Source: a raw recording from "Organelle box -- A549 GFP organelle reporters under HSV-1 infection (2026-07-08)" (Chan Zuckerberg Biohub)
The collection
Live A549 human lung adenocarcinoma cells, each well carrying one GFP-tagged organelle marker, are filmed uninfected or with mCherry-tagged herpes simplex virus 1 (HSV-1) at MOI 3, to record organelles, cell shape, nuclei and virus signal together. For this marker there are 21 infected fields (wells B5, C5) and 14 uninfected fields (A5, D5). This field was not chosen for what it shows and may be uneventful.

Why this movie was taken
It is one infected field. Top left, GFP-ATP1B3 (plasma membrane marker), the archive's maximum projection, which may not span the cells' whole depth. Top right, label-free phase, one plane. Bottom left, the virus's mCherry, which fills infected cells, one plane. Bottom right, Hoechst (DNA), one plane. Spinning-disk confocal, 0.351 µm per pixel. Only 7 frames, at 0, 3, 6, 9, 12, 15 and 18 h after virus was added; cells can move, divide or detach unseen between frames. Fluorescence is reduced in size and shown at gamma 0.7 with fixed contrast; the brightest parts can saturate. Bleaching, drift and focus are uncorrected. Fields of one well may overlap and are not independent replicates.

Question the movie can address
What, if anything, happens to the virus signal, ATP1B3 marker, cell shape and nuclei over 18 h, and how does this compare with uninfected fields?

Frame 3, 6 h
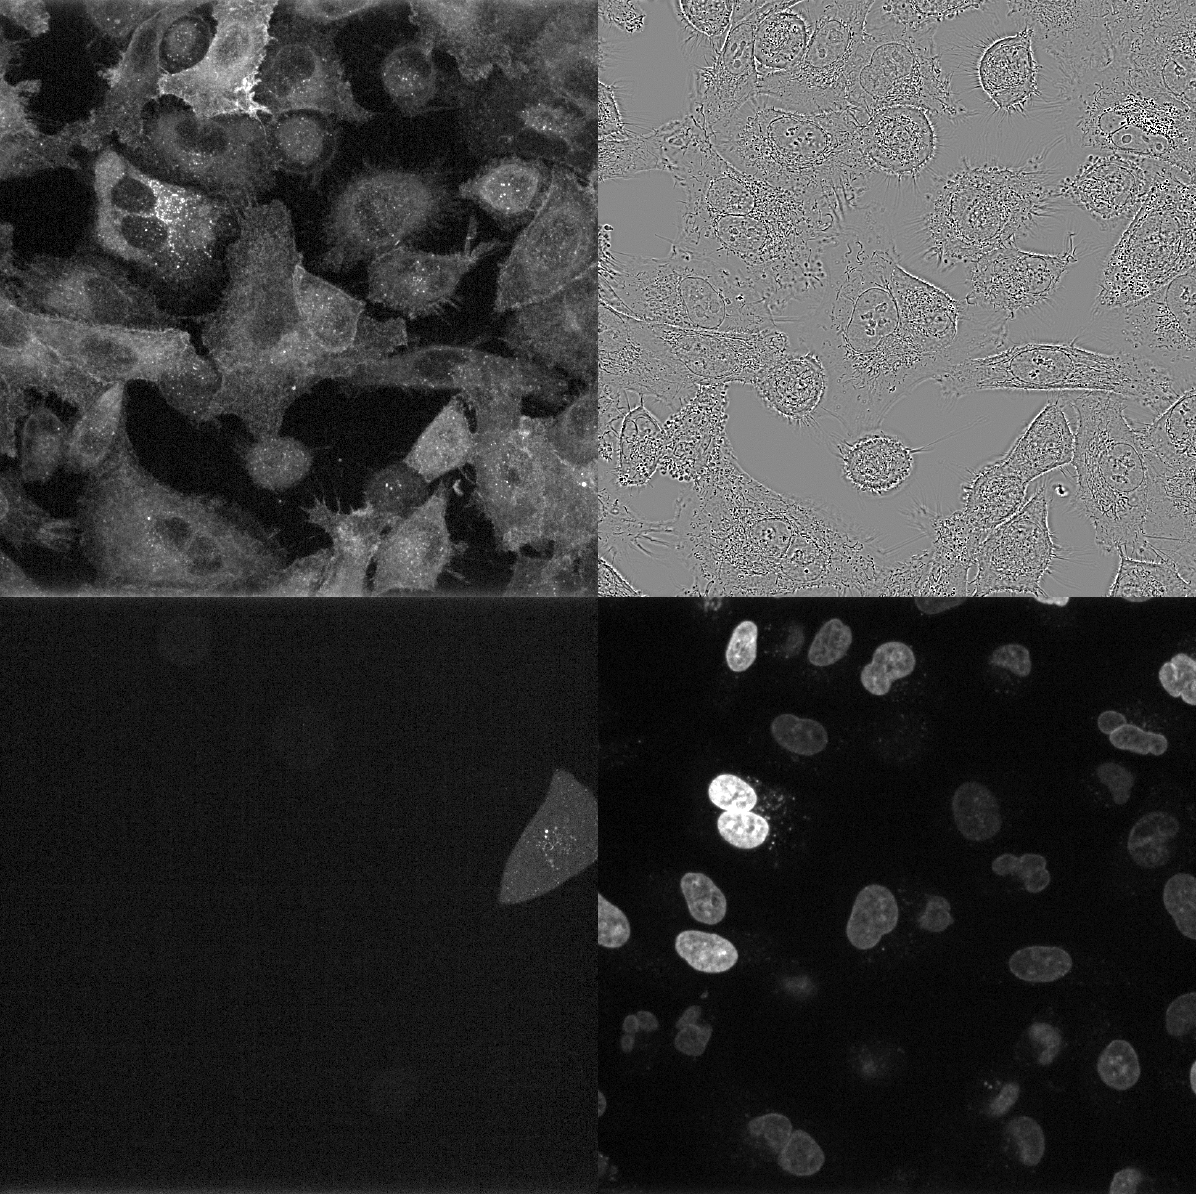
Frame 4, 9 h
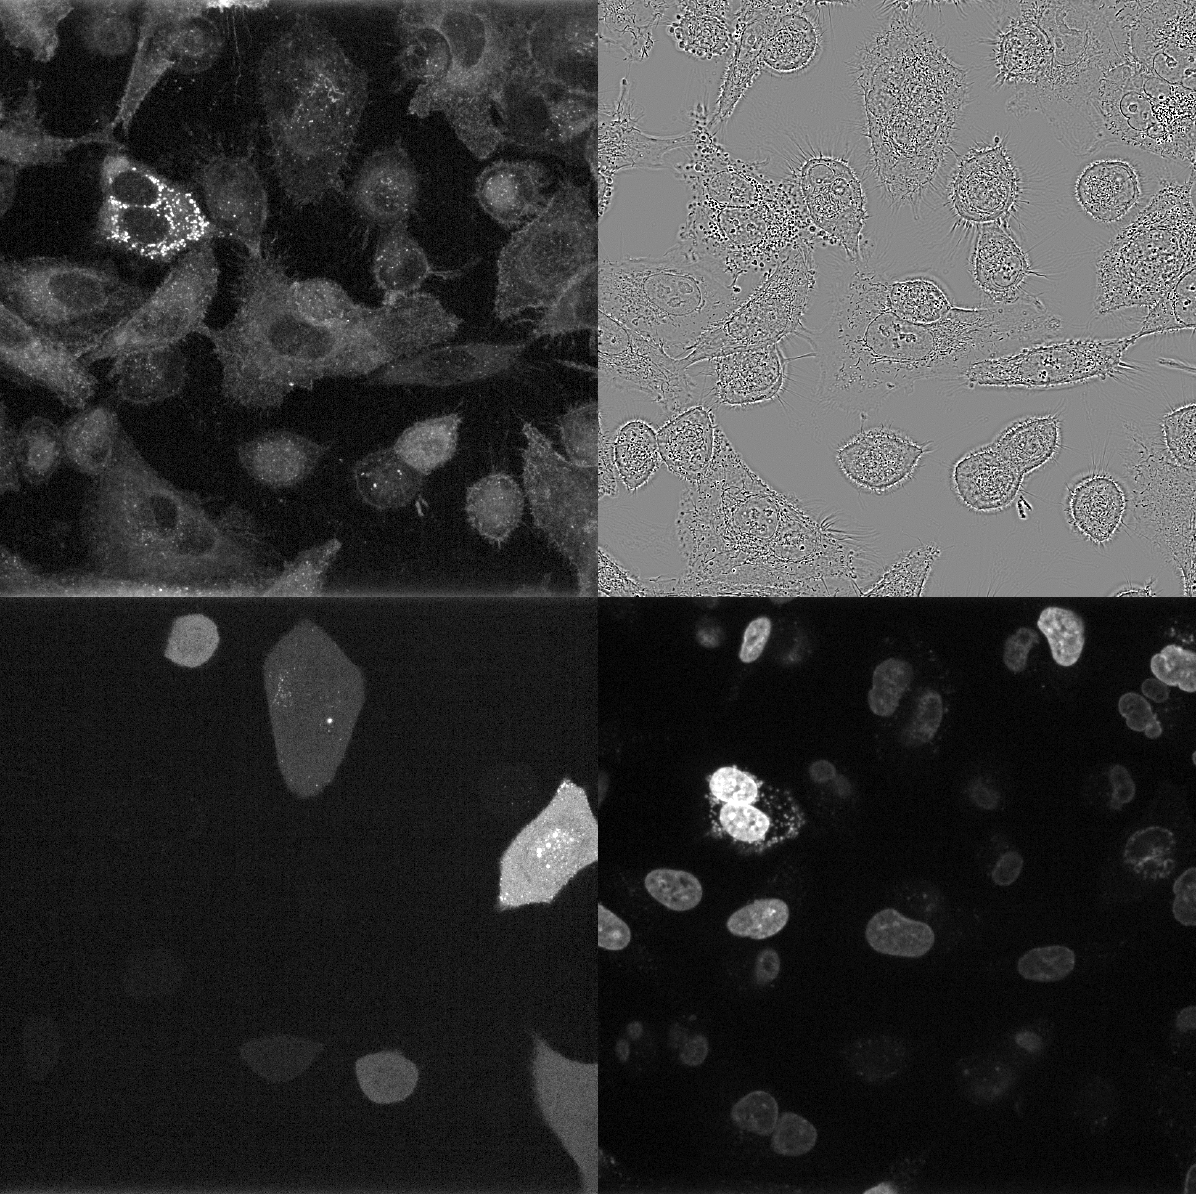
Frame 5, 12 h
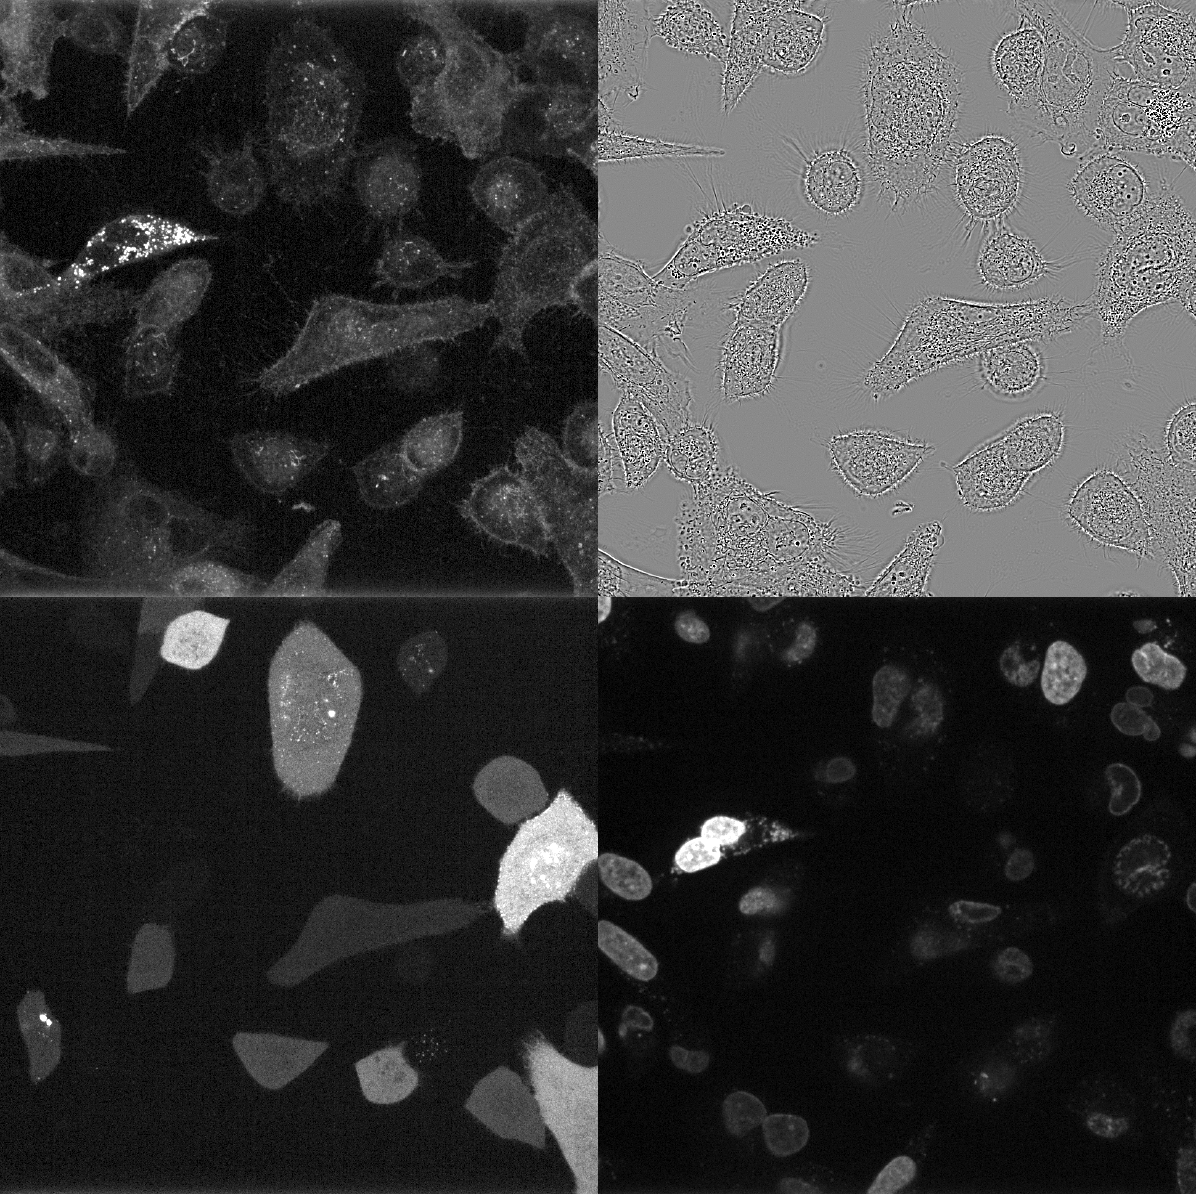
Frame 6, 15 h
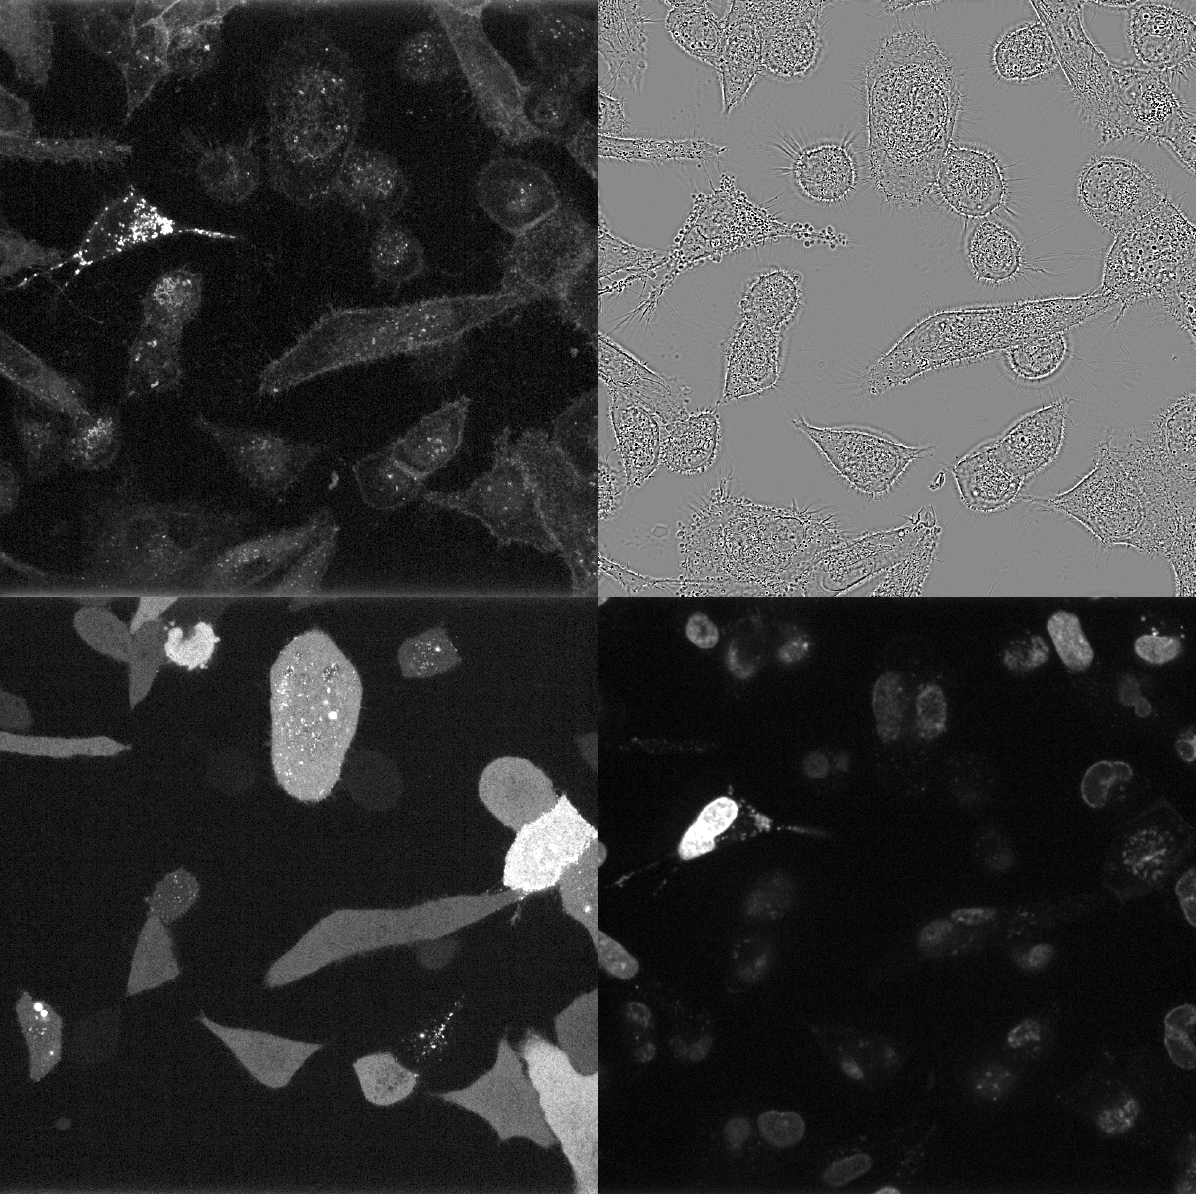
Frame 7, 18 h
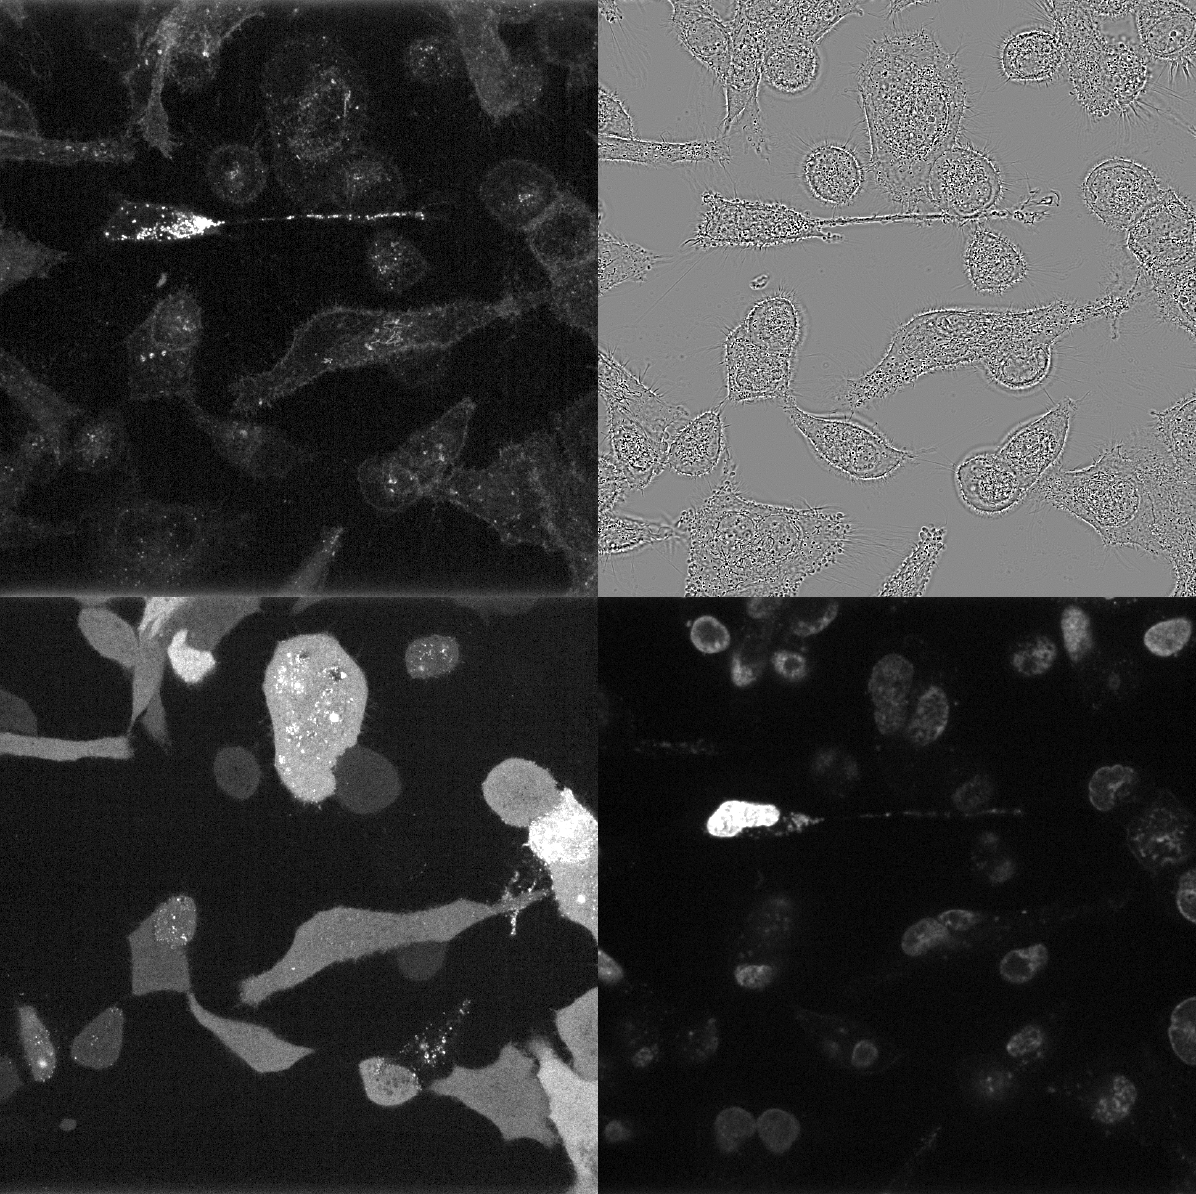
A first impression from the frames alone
A Hoechst-bright binucleate cell gains punctate ATP1B3 as its neighbours dim, and stays mCherry-dark for 18 h. Seen: this cell's ATP1B3 becomes intense and punctate, most sharply between 6 and 9 h, while neighbouring cells dim. Its two nuclei stay among the brightest with Hoechst and draw together, and no mCherry is detected while about three quarters of nuclei come to lie in positive cells. Puncta appear in both GFP and Hoechst. Its saturated nuclei stay dark in GFP, which argues against simple Hoechst bleed-through, and the lack of mCherry signal argues against broad-spectrum lipofuscin. Inference: ATP1B3 is probably collecting in endolysosomes that also hold dye. Established knowledge: DNA-binding dyes can interfere with DNA templates. High Hoechst retention could therefore restrict viral replication or expression, or both features could mark a stressed or senescent-like polyploid cell. One dark cell may also simply have escaped infection.

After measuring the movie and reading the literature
One bright-stained cell turns granular without virus signal
In a herpes-infected culture, one cell with two unusually dye-bright nuclei shrank, filled with bright granules by 9 hours and never showed the virus's red signal, but dye brightness did not predict which of 29 tracked cells stayed dark, so this is one unexplained cell and not a rule.

The decisive tests cannot be run here: viral stain, lysosome marker, unsaturated Hoechst, dye-free repeat. What follows concerns one cell.

The cell is real and striking. At 0 h it is flat, with two nuclei at 3.8 times the field's median Hoechst and a cluster of small ATP1B3-GFP and Hoechst puncta. Between 6 and 9 h punctum signal rises from 404 to 775, with saturation; diffuse GFP then falls from 0.25 to 0.04 by 12 h. Phase adds coarse granules, peripheral spheres and contraction to a spindle. This is not lasting net gain: labelled puncta become fewer, zone GFP falls throughout, and by 18 h punctum excess is below its start. Maximum projection of a contracting cell may inflate the rise, although phase shows the granules independently.

No diffuse mCherry appears by 18 h, when 27 of 33 nuclei in the field are positive by a threshold that 0 of 96 uninfected nuclei pass at that time.

The full combination is absent from 5 other movies. Its components are not: in uninfected D5_0, two bright nuclei keep Hoechst puncta without GFP change or contraction.

Dye restriction of the virus gets little support. Among 29 nuclei tracked to 18 h in four infected fields, initial Hoechst did not predict mCherry (rho 0.04, p 0.83). Dark: 2 of 5 bright nuclei and 6 of 24 others; without the focal nucleus, 1 of 4 and 6 of 24. A dim binucleate cell here also stayed dark. Power is low, tracking is automatic and favours still nuclei, and none of the other bright nuclei approached this load. One turned positive late and one stayed dark, which leans towards the idea. So an effect at extreme load is untested, not refuted.

The granules' nature is open. Hoechst-channel excess at them exceeds brightness-matched uninfected puncta at 5 of 5 times, and weak red does so at 3 of 5, including 0 h. That undercuts the first reader's argument against lipofuscin, though the 9 h GFP rise lacks a matching red rise. Endolysosomes are an inference.

Dark or abortively infected cells are known in HSV-1 cultures (PMC6570482), and a multiplexed study found no pre-existing state preferred by the virus (PMC10374626). Low-dose Hoechst can inhibit proliferation (PMC11468280). Seen: one dye-rich cell that became granular, contracted and stayed mCherry-dark. Untested: whether it was infected, what the granules are, and whether dye caused anything.

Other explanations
Probabilities overlap.
1. High Hoechst load blocks viral expression (about 8%). For: brightest nuclei in the field, no mCherry; one late and one dark bright nucleus elsewhere. Against: no relation in 29 or 46 tracks, 3 bright nuclei positive, a dim binucleate cell dark. Untested at saturating load.
2. Dye or light toxicity drives the granules and contraction (about 20%). For: change is strongest in the most dye-loaded cell, with dye-positive puncta. Against: the D5_0 bright pair stays flat for 18 h, though less bright (0.67 to 0.73). Light and dye dose are not in the record.
3. Infected but abortive or reporter-dark (about 20%). For: it loses diffuse GFP and contracts, as infected neighbours do. Against: its GFP loss is later and more abrupt than the field's, and nuclei keep chromatin texture to 12 h without the rim pattern of many positive cells.
4. Puncta partly lipofuscin-like or other autofluorescence (about 30%). For: Hoechst-channel excess above matched puncta at all 5 times and red excess at 3 of 5, including 0 h. Against: the sharp GFP rise at 9 h has no matching red rise (0.0021 at 6 h, 0.0025 at 9 h).
5. Display, bleed-through or projection alone (under 5% for the change). Bright nuclei are dark in GFP and single-plane phase shows granules independently. But maximum projection and contraction can inflate the local punctum rise, and saturation hides its size.

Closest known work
Nearest: PMC6570482 (eLife 2019; opened, passages): at MOI 2 about half of fibroblasts became ICP4-positive, and negative cells are judged abortively infected. Same: reporter-dark cells in a high-MOI HSV-1 culture. Differs: fibroblasts, ICP4-YFP, no ATP1B3 or Hoechst relation. What is left as new: one dark cell with dye-holding ATP1B3-GFP granules, without a shown cause.
PMC10374626 (Nat Commun 2023; opened, passages): no pre-existing cell state favoured by the virus among chosen markers; cell cycle or size does not explain variation, though G1 cells were less often infected. Differs: fixed cells, main map in HeLa (A549 included for cell cycle), no live dye load.
PMC11468280 (2023; opened, passages): 57 nM Hoechst 33342 inhibits proliferation. Differs: no virus, no puncta.
PMC5113006 (search opening only): single-cell differences in Hoechst retention through ABCG2 efflux and DNA binding. Differs: no infection.
PMC4510924 (search opening only): blue light on lipofuscin-loaded retinal cells permeabilises lysosomes. Differs: retinal cells.

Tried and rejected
First measures of Hoechst at GFP puncta were biased by nuclear halo (negative values); replaced by a local 6-pixel displacement null and brightness-matched uninfected puncta. Red excess at 15 to 18 h in a check discarded because mCherry neighbours enter the zone. Red thresholds of 0.008 to 0.015 abandoned: they pass uninfected nuclei; 0.0167 used instead. My first draft said the cell loses diffuse GFP on the neighbours' timetable; a check shows it is later, so that was withdrawn. The automatic joint search found no second example but misses puncta close to nuclei. The field's other saturated nucleus (0.81 at 0 h) appeared to fade to 0.58 and 0.49 by 6 h and could not be followed further. The two brightest interior C5_7 nuclei could not be followed to the end. Searches for Hoechst blocking HSV-1 found no direct test.

